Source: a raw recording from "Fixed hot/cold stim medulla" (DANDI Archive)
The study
The authors image live larval zebrafish while the water flowing past them is warmed and cooled, and ask how neurons of the medulla represent hot and cold.

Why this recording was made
It is one of many; optical planes were recorded one after another, each in its own run of the same temperature sequence. This is plane index 10 of fish 95 (6 days old, nac -/-; Elavl3-H2B:GCaMP6s), aimed at the medulla; neighbouring regions may be in the field. The indicator sits in neuronal nuclei: each small spot is a nucleus, brighter when its neuron is active. One grey panel, 171 frames, each a 6.3 s average, 0-1068 s; 0.893 µm per pixel (field about 400 µm). Approximate temperatures: 24.6 °C to 30 s; 18.7 at 78 s; 25.0 at 104 s; 24.0 at 137 s; 30.2 at 161 s; 28.5 at 196 s; 33.4 at 219 s; 31.7 at 320 s; about 18.4 from 419-499 s; about 25 from 544-629 s; about 32 from 662-733 s; 25.5 at 811 s; about 18.3 from 926-971 s; 28.1 at 1008 s; 25.3 at 1053 s; 30.1 at 1068 s. Contrast is fixed; smoothed; no motion or bleaching correction, so focal drift can mimic brightness changes. Averaging hides fast events; orientation is not stated.

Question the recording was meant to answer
Does nuclear fluorescence change with water temperature, and if so where and when?

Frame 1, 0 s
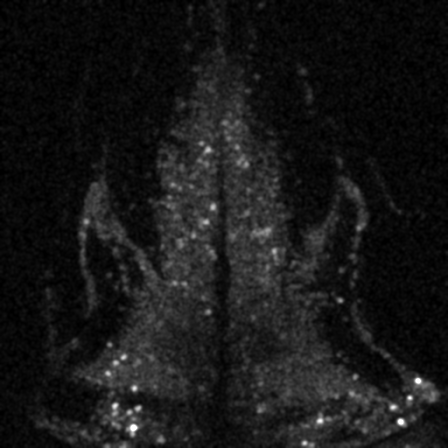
This is the hindbrain of a living larva, probably cut close to horizontally: two halves of packed neuronal nuclei flank a dark midline and taper toward what is likely the spinal cord, so the broad flared end is probably rostral, near the cerebellum. The curved strands beside the brain are probably tissue around the ear or cranial ganglia and nerves, but one plane cannot settle that.

In other larval zebrafish work, trigeminal and other somatosensory neurons sense skin temperature and pass it to the hindbrain, where cells encode warming, cooling or absolute level and help set swimming. When a neuron fires, calcium enters through voltage-gated channels and spreads into the nucleus, where H2B-GCaMP6s brightens and then fades over seconds. That slow reporter suits sustained or summed activity, not single spikes. The coming warm and cold steps test which nuclei follow temperature, and whether they follow its level or its change.

At the roughly 24.6 °C baseline, most medullary nuclei are dim, with a scattered minority brighter on both sides of the midline and the brightest clustered laterally at the flared end. These cells may be spontaneously active, or simply carry more indicator; one frame cannot separate the two, and nothing here is yet a temperature response.

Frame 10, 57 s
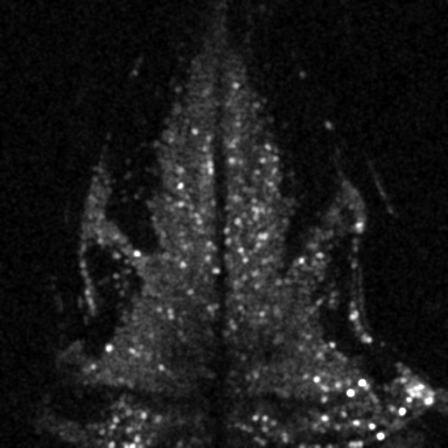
As the water cools, a subset of hindbrain neurons is becoming active, probably driven by the falling temperature. The larva's position relative to the focal plane changes between 0 and 13 s, so 0 s is a poor baseline. From 19 s the anatomy holds nearly still, and most nuclei stay dim through 25 s. By 38 s, after cooling starts, bright nuclei appear in the lateral rostral tissue and a few in the medulla. By 50-57 s many more have joined, while neighbours stay dim. Such patchy, growing brightening suits nuclear calcium building up in selected cells better than a uniform effect of cold on the indicator.

One half of the medulla and its rostral flank respond more strongly, perhaps because the plane is tilted or the activity is lateralised. Some nuclei in the strand beside the brain also brighten, suggesting it includes neurons. Cold-sensing input could drive this, but swimming or arousal could too. With temperature still falling, level and rate of cooling cannot yet be separated.

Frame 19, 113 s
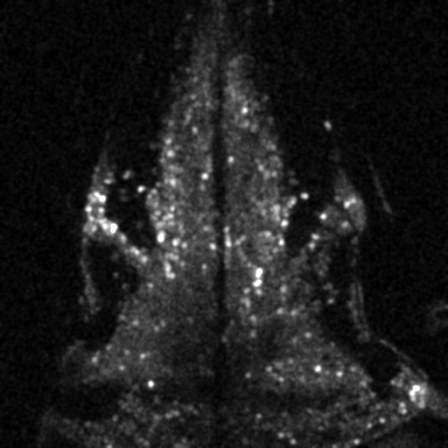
A broad cold-associated population peaks and then shuts down as the water rewarms. From 57 to 75 s, as the water nears its coldest, more medullary nuclei brighten and both halves become engaged, so the earlier one-sidedness was partly a matter of timing, though the rostral flank stays lopsided. Many medullary nuclei are still bright at 88 s, but most are dim by 94-101 s, near 25 °C. Their persistence past the turn toward warming could mean they track cold level, or simply that nuclear calcium lags.

A small lateral cluster in one medullary half brightens at 94-101 s against this decline, perhaps a rewarming response, and a cluster in the opposite half follows from 107 s. At 113 s a different pattern appears: nuclei in both side strands and along the medulla's lateral margins are bright together. The tissue is drawn out lengthwise in that frame, which suggests the larva moved, so sensory ganglia and hindbrain cells active during a swim or struggle are a likely reading. The outlines also change, so a shifted plane may be exposing some different cells, and I would not yet call this warm-driven.

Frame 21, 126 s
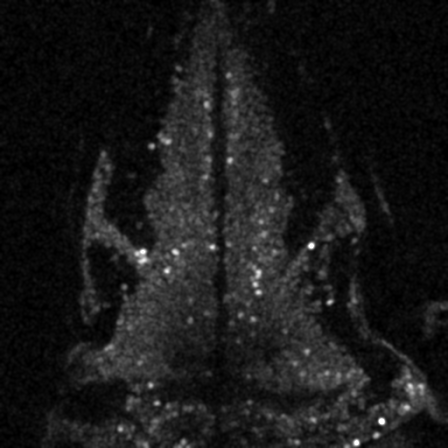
The brief burst of activity along the medulla's margins and in the side strands ends, and most of the medulla settles back to quiet while the water stays near baseline at 24-25 °C. Nearly all the marginal and strand nuclei that were bright at 113 s are dim by 119 s and remain so at 126 s. The burst came about 9 s after rewarming ended, in a frame smeared as if the larva had moved, so a passing swim or struggle fits better than a sustained warmth signal, although the preceding warming may have provoked it. Loss within one frame is fast for a nuclear reporter, and the strand's outline and the cells at the margin changed at the same time, so a shift of the plane probably contributes.

A few neurons stay bright across that shift: a short row in one medullary half, fading slightly by 126 s, a nucleus beside the midline, and some in the rostral flank. A tight group where one strand meets the brain is bright at 119 and 126 s. These may be tonically active or rich in indicator; the next warming step can test them.

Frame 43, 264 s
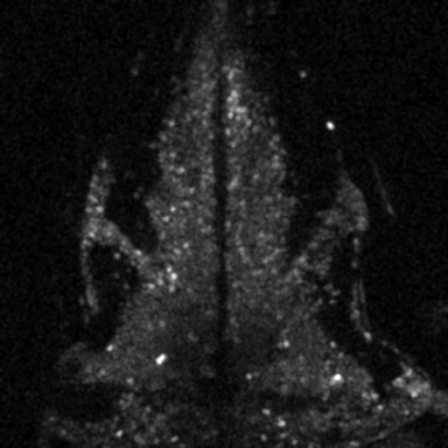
Warming recruits a broad set of hindbrain neurons, but mostly briefly. As the water climbs toward 30 °C, nuclei along both medullary margins and in one side strand are bright at 151 s, yet most are dim by 157-163 s with the water warmer still. The tissue is smeared lengthwise at 144 and 151 s, so the larva probably moved as this burst began, and warming-triggered swimming is a strong alternative to a direct warmth response. The 113 s burst shared this pattern and smear.

During the steeper heating toward 33 °C, margin neurons and caudal nuclei light up more gradually, from 207 to 220 s, and fade by 239 s, while the strand answers more weakly. The tissue is not smeared at 220 s, so this response owes less to visible movement and better suits sensitivity to warming rate, or adaptation.

Other neurons outlast these bursts. Rows beside the midline in the narrow caudal medulla stay bright from 170 through 239 s, perhaps carrying warm level or a lasting motor state. The group where the strand meets the brain is bright throughout, so it is not specific to warming. At 264 s, the moderate, lopsided rebrightening comes with shifted tissue outlines, so I would not call it a third response.

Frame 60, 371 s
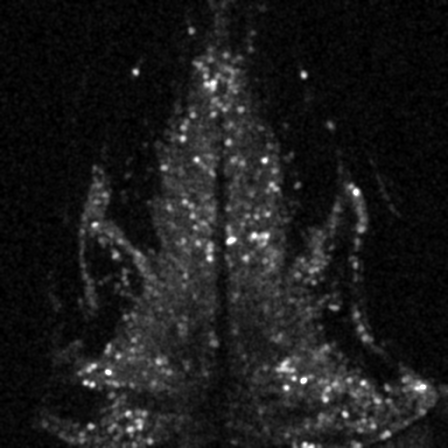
A second cooling response is building, after a long warm hold broken only by modest shared brightenings. At 270 and 295 s, with the water still near 32 °C, nuclei along the medullary margins and in one side strand brighten together for a frame or so and then fall back, while the lone cells outside the brain hold steady. Brief bouts of activity fit these better than warmth or drift. Otherwise most medullary nuclei stay dim, consistent with adaptation to sustained warmth. The caudal rows beside the midline dim by 283 s but return at 295 s, so they flicker rather than report warm level steadily.

By 333-352 s a cluster in one medullary half strengthens and a caudal group appears. By 371 s scattered nuclei in both halves and both rostral flanks are bright while neighbours remain dark, resembling the first cooling. If the water is still near 25 °C, as a steady ramp would imply, this favours sensitivity to falling temperature over absolute cold, though swimming could contribute.

Neurons at the inner end of one side strand, bright through 333 s, largely disappear by 371 s, perhaps losing warm drive. However, the strands and caudal outline change, and isolated cells outside the brain emerge together with the caudal group, so a shifted plane probably explains that group and some of the losses.

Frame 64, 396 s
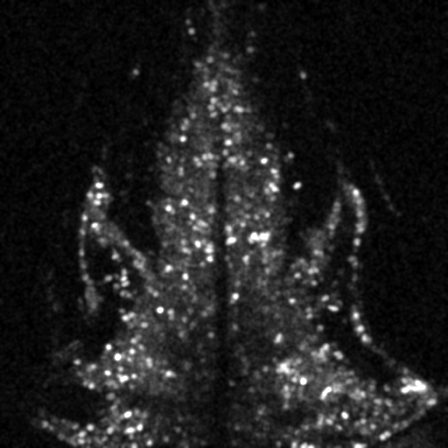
Cooling recruits hindbrain neurons one after another. On a steady ramp the water would now be about 21-22 °C, and most existing responders hold or gain brightness while new ones join. A nucleus beside the midline and another farther lateral in the opposite half are faint at 377 s, bright by 383 s and stay bright. The rostral flanks fill in mainly at 390-396 s, with many neighbours still dark. Staggered, lasting onsets suit cells with different cold thresholds, or different rates of nuclear calcium build-up; a brief shared swim bout would be more synchronous.

Such strong growth below baseline temperature weakens my 371 s preference for falling temperature over absolute cold; the coming cold hold should help separate them.

Nuclei at the outer end of one strand, and a small group between it and the brain, brighten late, so side tissue is not purely warm-linked. The main outlines hold, but the caudal group and some isolated cells outside the brain dim, so slight focal drift may contribute there.

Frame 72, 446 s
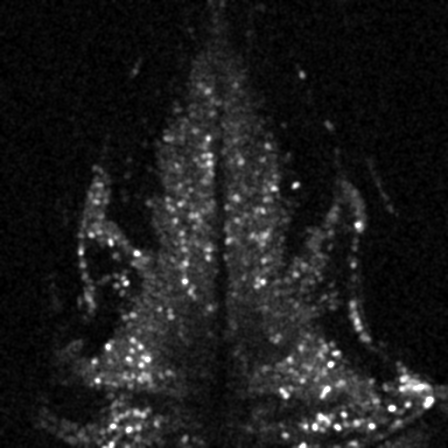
The cooling response crests and then subsides while the water stays cold. Medullary neurons are most widely active at about 402-415 s, as the ramp ends near 18.4 °C. Many then fade by 440-446 s with no rewarming, including the strong lateral cluster in one half and the nuclei beside the midline. This decline favours adaptation, or sensitivity to falling temperature, over a steady report of absolute cold, and so restores some weight to my 371 s preference. Declining swimming could produce the same fade.

Not every neuron follows. By 421-427 s, short lengthwise rows stand out in both rostral medullary halves, and their rostral-end nuclei are still bright at 446 s, as are cells in the rostral flanks. These may carry sustained cold. An isolated cell outside the brain also stays bright, which argues against uniform dimming.

However, the caudal tip loses its bright nuclei and the rostral outlines change, so focal drift probably removed some responders and exposed others. The adaptation reading remains provisional.

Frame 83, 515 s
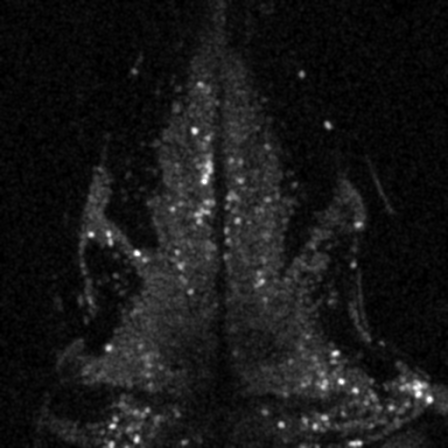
Most hindbrain neurons relax further during the cold hold, leaving a smaller group active. The steepest loss comes early: between 446 and 459 s the rostral flanks and many medullary nuclei dim with the water still near 18.4 °C, after which the medulla declines more slowly. This extends the case for adaptation or sensitivity to cooling, although waning arousal or swimming could also contribute.

A paired group in one rostral medullary half stays visible throughout, while the opposite row loses its brightest nucleus but keeps others. A short row beside the midline farther caudally remains bright to 515 s, and a nearby nucleus stands out from 490 s. These cells may carry sustained cold or a motor state, but lasting into early rewarming argues against simply shutting off with cooling's end.

Between 503 and 515 s, as rewarming begins, more medullary nuclei and the group between strand and brain fade, perhaps losing cold drive. The isolated cell I cited against uniform dimming faded by 459 s, so that argument no longer holds; shifting outlines beside the brain suggest drift contributes.

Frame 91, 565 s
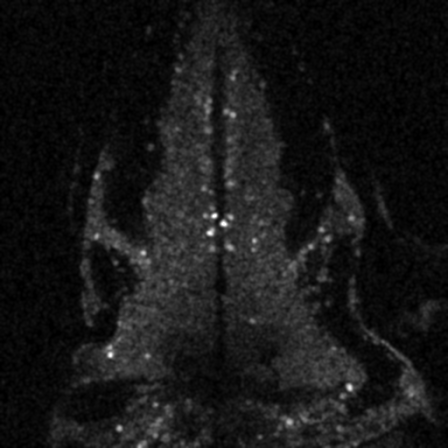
Rewarming ends most of the remaining cold-period activity, but the larva's position relative to the plane changes too much to credit that to neurons alone. Many scattered medullary nuclei, much of the row beside the midline and the lateral rostral cluster are still bright at 521 s but dim or gone by 534 s, before the water settles near 25 °C. Losing cold drive fits, but isolated cells outside the brain disappear in stages while the rostral flank and its adjoining strand change outline. Thermal movement of the preparation could couple drift to temperature, weakening my earlier cold and adaptation readings.

Several nuclei in one side strand are bright at 534 s and mostly fade by 547 s, perhaps a brief rewarming response. Neurons flanking the midline in the middle medulla become prominent from 540 s, forming a two-sided cluster by 559 s that persists at 565 s. They may be tonically active cells newly brought into focus, or neurons released from cold suppression.

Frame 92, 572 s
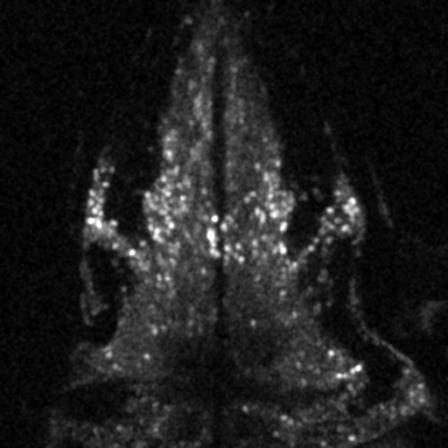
A widespread burst recruits the medulla and both side strands within one 6.3 s frame, with the water holding near 25 °C. Dozens of nuclei light up together in both lateral medullary margins and through both strands, while the rostral medulla stays mostly dim and the caudal medulla brightens only modestly. The strands and margins were already in the plane at 565 s and keep their main outlines, so drift alone cannot explain this.

The tissue is drawn out lengthwise in this frame, more than in any other so far, so the larva probably moved along its axis while the burst began. With no temperature step, a swim or struggle is the likely cause, with the strands, if they are cranial sensory ganglia, perhaps reporting movement or touch. Two other planes of this fish show similar bursts at about 597 and 609 s in the same hold, so such bouts recur here with variable timing; a delayed effect of rewarming remains possible. The pattern resembles the bursts at 113 and 151 s, which carried the same smear, so my 264 s reading of warming-rate sensitivity was too strong for 151 s: warming may simply trigger this shared state more often. The unsmeared 220 s response is less easily explained this way.

The midline cluster changes from two-sided to a stronger row on one side, and some isolated cells outside the brain fade, so the plane probably shifted slightly too.

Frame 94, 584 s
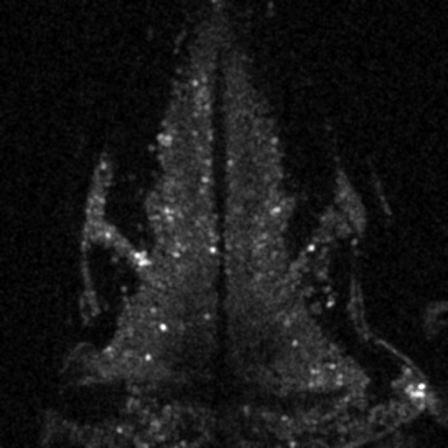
The shared burst ends within about 12 s, with the water still near 25 °C. At 578 s both medullary margins and one side strand remain strongly active, while much of the opposite strand has already dimmed; by 584 s most neurons in all these regions are quiet. This rise and fall without a temperature step suits a brief swim or struggle, followed by calcium clearing from nuclei. The outlines shift slightly at 578 s, so movement of the plane probably sharpens the apparent shutdown.

A few cells outlast it. The inner-end group of one strand becomes more prominent at 578-584 s, perhaps tonically active and better focused. The lateral rostral cluster outside the brain, perhaps a cranial ganglion, was dark at 565 s and brightens mainly at 578-584 s, just after the margins, so it is more likely recruited during or after the movement than tonically active. A small caudal-margin group, conspicuous at 578 s, persists more weakly.

The midline cluster falls from a row at 578 s to one bright nucleus at 584 s, which weakens my 565 s suggestion of tonic activity, although the plane shift may hide some cells.

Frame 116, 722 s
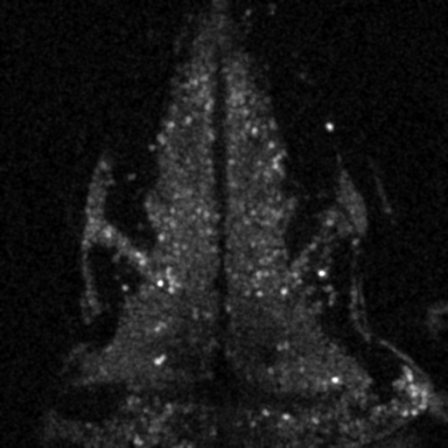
Warming replaces the neurons active near baseline with several other groups, which peak at different times. At 609-628 s a sparse set of nuclei flanks the midline: the single nucleus left at 584 s, still bright, a fainter partner opposite it, and a pair about 35-40 µm farther caudal than the 565 s cluster. They are mostly different cells from that cluster, so its own persistence is not shown. They are mostly dim by 653 s as the water warms and may be suppressed by warmth, or belong to neurons active only around baseline.

At 653 s, scattered margin nuclei brighten. By 678 s, with the water near 32 °C, most of the medulla is quieter, but the lateral rostral cluster outside the brain, dim at 609-628 s, is intensely active, as are rows beside the caudal midline. Similar rows in the first warming revive the case for warm-linked cells. If the cluster is the trigeminal ganglion, it could supply heat input, but the same region was brighter still in the first two coolings and also lit up around the 572 s burst, so it is not a pure heat signal. Paired groups near the strand-brain junctions are strongest at 697 s, then fade by 722 s during the hold, suggesting delayed recruitment and adaptation, or movement.

An isolated cell outside the brain brightens by 678 s, so a shifted plane may contribute.

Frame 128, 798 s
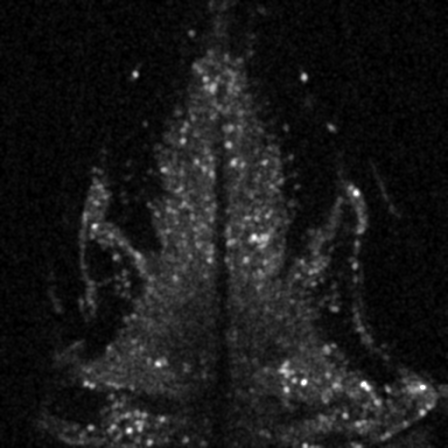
Cooling from the warm hold is recruiting hindbrain neurons again, while the water is probably still above baseline, near 26-27 °C on a steady ramp. The lateral rostral cluster outside the brain fades by 748 s, consistent with losing warm drive or adapting. Many medullary nuclei and one side strand brighten moderately at 760 s, then the medulla partly settles. A lateral group in one medullary half begins to show at 773 s and strengthens through 798 s, when scattered nuclei near the midline join it; the rostral flank on that side fills in from 785 s. Recruitment this early favours falling temperature over absolute cold.

The plane clearly shifts between 773 and 785 s: the caudal medulla changes outline, isolated cells appear outside the brain, and a bright strand-brain junction nucleus vanishes. A similar junction loss and caudal group marked the second cooling, so the preparation probably moves with temperature. The steadier outlines from 785 to 798 s make the late medullary gains more credible than the caudal group.

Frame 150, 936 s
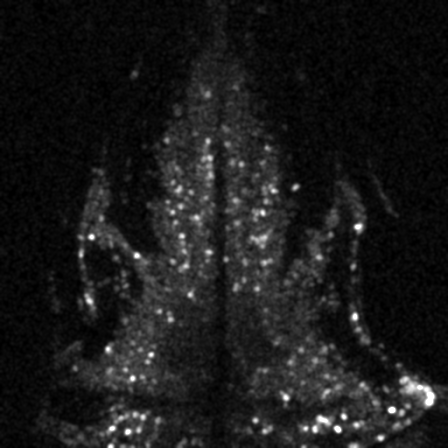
Hindbrain neurons respond to cooling in two waves, the colder recruiting far more cells, with a burst between them. The group that joined on leaving warmth, including the lateral cluster in one medullary half, is still active at 823 s and fades by 842-848 s. The water then only drifts from about 25.5 to 24.5 °C, so these cells quieten without being rewarmed, which strengthens my 798 s preference for falling temperature.

At 854 s, with no temperature step, both medullary margins and one side strand light up together; the strand and margins stay bright at 861 s, when the far lateral rostral cluster peaks, and are nearly silent by 867 s. The tissue is smeared lengthwise at 854 s, so a swim or struggle is likely, as at 572 s. Strand outlines shift and caudal cells fade afterwards, so the movement probably moved the plane as well.

As cooling resumes after 867 s, nuclei beside the midline brighten from 873-880 s, and by 911-936 s many cells in both medullary halves, the rostral flanks and both side strands are active, as the water reaches about 18.3 °C. About three-quarters of the medullary nuclei bright near the end of this wave match positions bright in the first cooling, so largely the same cells return. The far lateral rostral cells brighten strongly too. The steadier outlines from 892 s make this wave credible, although arousal could contribute.

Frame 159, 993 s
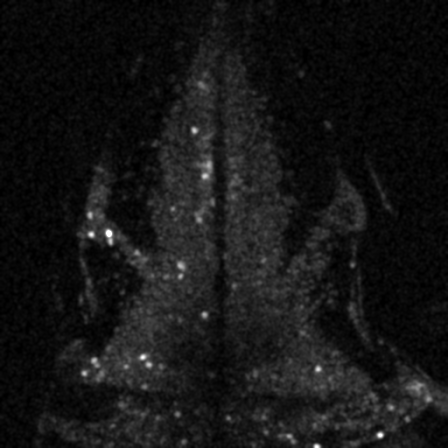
The third deep cold response subsides in two stages: a gradual relaxation during the hold, then a sharper loss on rewarming. Between 942 and 967 s, with the water still near 18.3 °C, rostral flank nuclei dim, much more on one side, and the far lateral rostral cluster weakens slightly, while many medullary neurons fade slowly. This repeats the earlier long cold hold, and the same relaxation appears in three other planes of this fish and in two other larvae, which strengthens the case for adaptation or sensitivity to falling temperature over drift, although waning arousal also fits.

By 993 s, in rapidly warming water, most remaining medullary nuclei, the lateral cluster and a long-lasting strand nucleus are dim. Losing cold drive is plausible, but the strand's outline and isolated cells outside the brain also change, so drift probably exaggerates this loss.

A few neurons run against the trend. A pair beside the midline and a few rostral flank nuclei brighten around 974-980 s, perhaps an early rewarming response, but mostly vanish by 993 s. The opposite strand and flank then show different bright nuclei, which could be warming-driven or newly in focus. Part of the row beside the midline persists, again outlasting cooling.

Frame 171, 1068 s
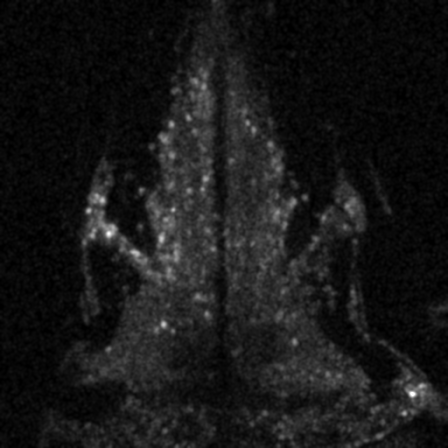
Two steep warming steps are each accompanied by a burst of hindbrain activity. At 1005 s, near the peak of fast rewarming, many nuclei in both medullary halves and one side strand are moderately active, but most are quiet by 1018 s in still-warm water. At 1068 s, near 30 °C and still warming, both lateral medullary margins and the strands light up again, with little change in the far lateral rostral cluster. The tissue is smeared lengthwise in both frames, so the larva probably moved each time. The first burst is reproducible: in three other planes of this fish and in two other larvae a burst falls at 993-1011 s during the same step. Fast warming therefore probably triggers this state, but a swim or struggle explains it at least as well as a direct code for warming rate.

Between the bursts, rows flanking the caudal midline strengthen by 1030 s and persist through 1055 s as the water cools toward 25 °C, then become less distinct by 1068 s. This partly echoes the 540-653 s sequence and suits neurons active near baseline, or a lasting after-effect of warming. The strand-brain junction group persists from 1018 to 1055 s but is no longer distinct at 1068 s, when smear and changed outlines suggest the tissue moved.

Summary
Skin thermosensors, in other larval zebrafish work, relay temperature to hindbrain neurons that help set swimming. Active neurons admit calcium, which brightens nuclear GCaMP6s over seconds. Here, cooling recruited scattered neurons in both medullary halves and the rostral flanks at 38-88 s, about 345-415 s and 880-949 s, largely the same nuclei each time. A smaller wave at 773-823 s began on leaving warmth and faded as the water steadied near 25 °C. During both long cold holds (421-499 s, 926-971 s) many of these cells faded, though a minority lasted, including rows in the rostral medulla at 446-515 s. Warming instead brought brief bursts along both medullary margins and in the side strands (151, 1005, 1068 s), with a more gradual margin and caudal response at 207-220 s and caudal midline rows outlasting some of them. Similar bursts at 572 and 854 s came without any temperature step. Most of these bursts coincide with lengthwise smearing of the tissue, so the larva probably moved. Adaptation, or sensitivity to temperature change, could explain most of the cold response. The focal plane shifted repeatedly, sometimes in step with temperature, so the gain or loss of single cells is often uncertain.

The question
Yes for cooling, less clearly for warming. Scattered medullary and rostral flank nuclei brighten in each major cooling (peaks at 75, 415 and about 949 s). The strongest evidence is recurrence, patchiness among dark neighbours, and gains while outlines were steady (50-57, 383-396, 892-936 s). About three-quarters of the medullary nuclei bright near 942 s, and about half of those at 415 s, match positions bright at 75 s, against under a tenth by chance; few match those bright at 220 s or in the 572-578 s burst. Three other planes of this fish and two other larvae show the same three cold peaks. Fading during constant cold (440-459, 942-967 s) in all six recordings, and the loss of the 773-823 s wave without rewarming, favour responses to change or adaptation over a pure report of level, though waning arousal remains possible. Margin and strand nuclei brighten around fast warming (151, 1005, 1068 s), and the burst near 1000 s occurs in all six recordings, but 572 and 854 s resemble these near 25 °C, so they are not specific to warmth. Firm single-cell tuning still needs registration in depth and behaviour.

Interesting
First, the bursts at 572 and 854 s recruit the margins and one or both strands within one frame and end within about 13 s, much like the warming bursts, and share their smear. Fast warming may trigger a shared motor or arousal state that also arises spontaneously. Fairly sure. Test by tracking the tail, then repeating under paralysis while recording motor nerves.

Second, sparse midline nuclei become prominent near 25 °C after cold or changing temperature (540-565, 596-628, 1030-1055 s) and fade when it changes again, yet were not conspicuous at the first baseline. The cells are only partly the same each time. This could be rebound from cold or a memory of recent temperature. Low confidence, because the plane moved. Test by approaching 25 °C from cold and from warm in random order, with volumetric registration.

Third, the far lateral rostral cluster is most active in cold (75-88, 415, 936 s), less so in heat (220, 678 s), and also follows the bursts at 572 and 854 s by about one frame. It may be a cranial ganglion holding mixed cold, heat and touch or movement cells. Low to moderate confidence. Test by registering it to an atlas, labelling trigeminal neurons, and ablating them while recording the medulla.

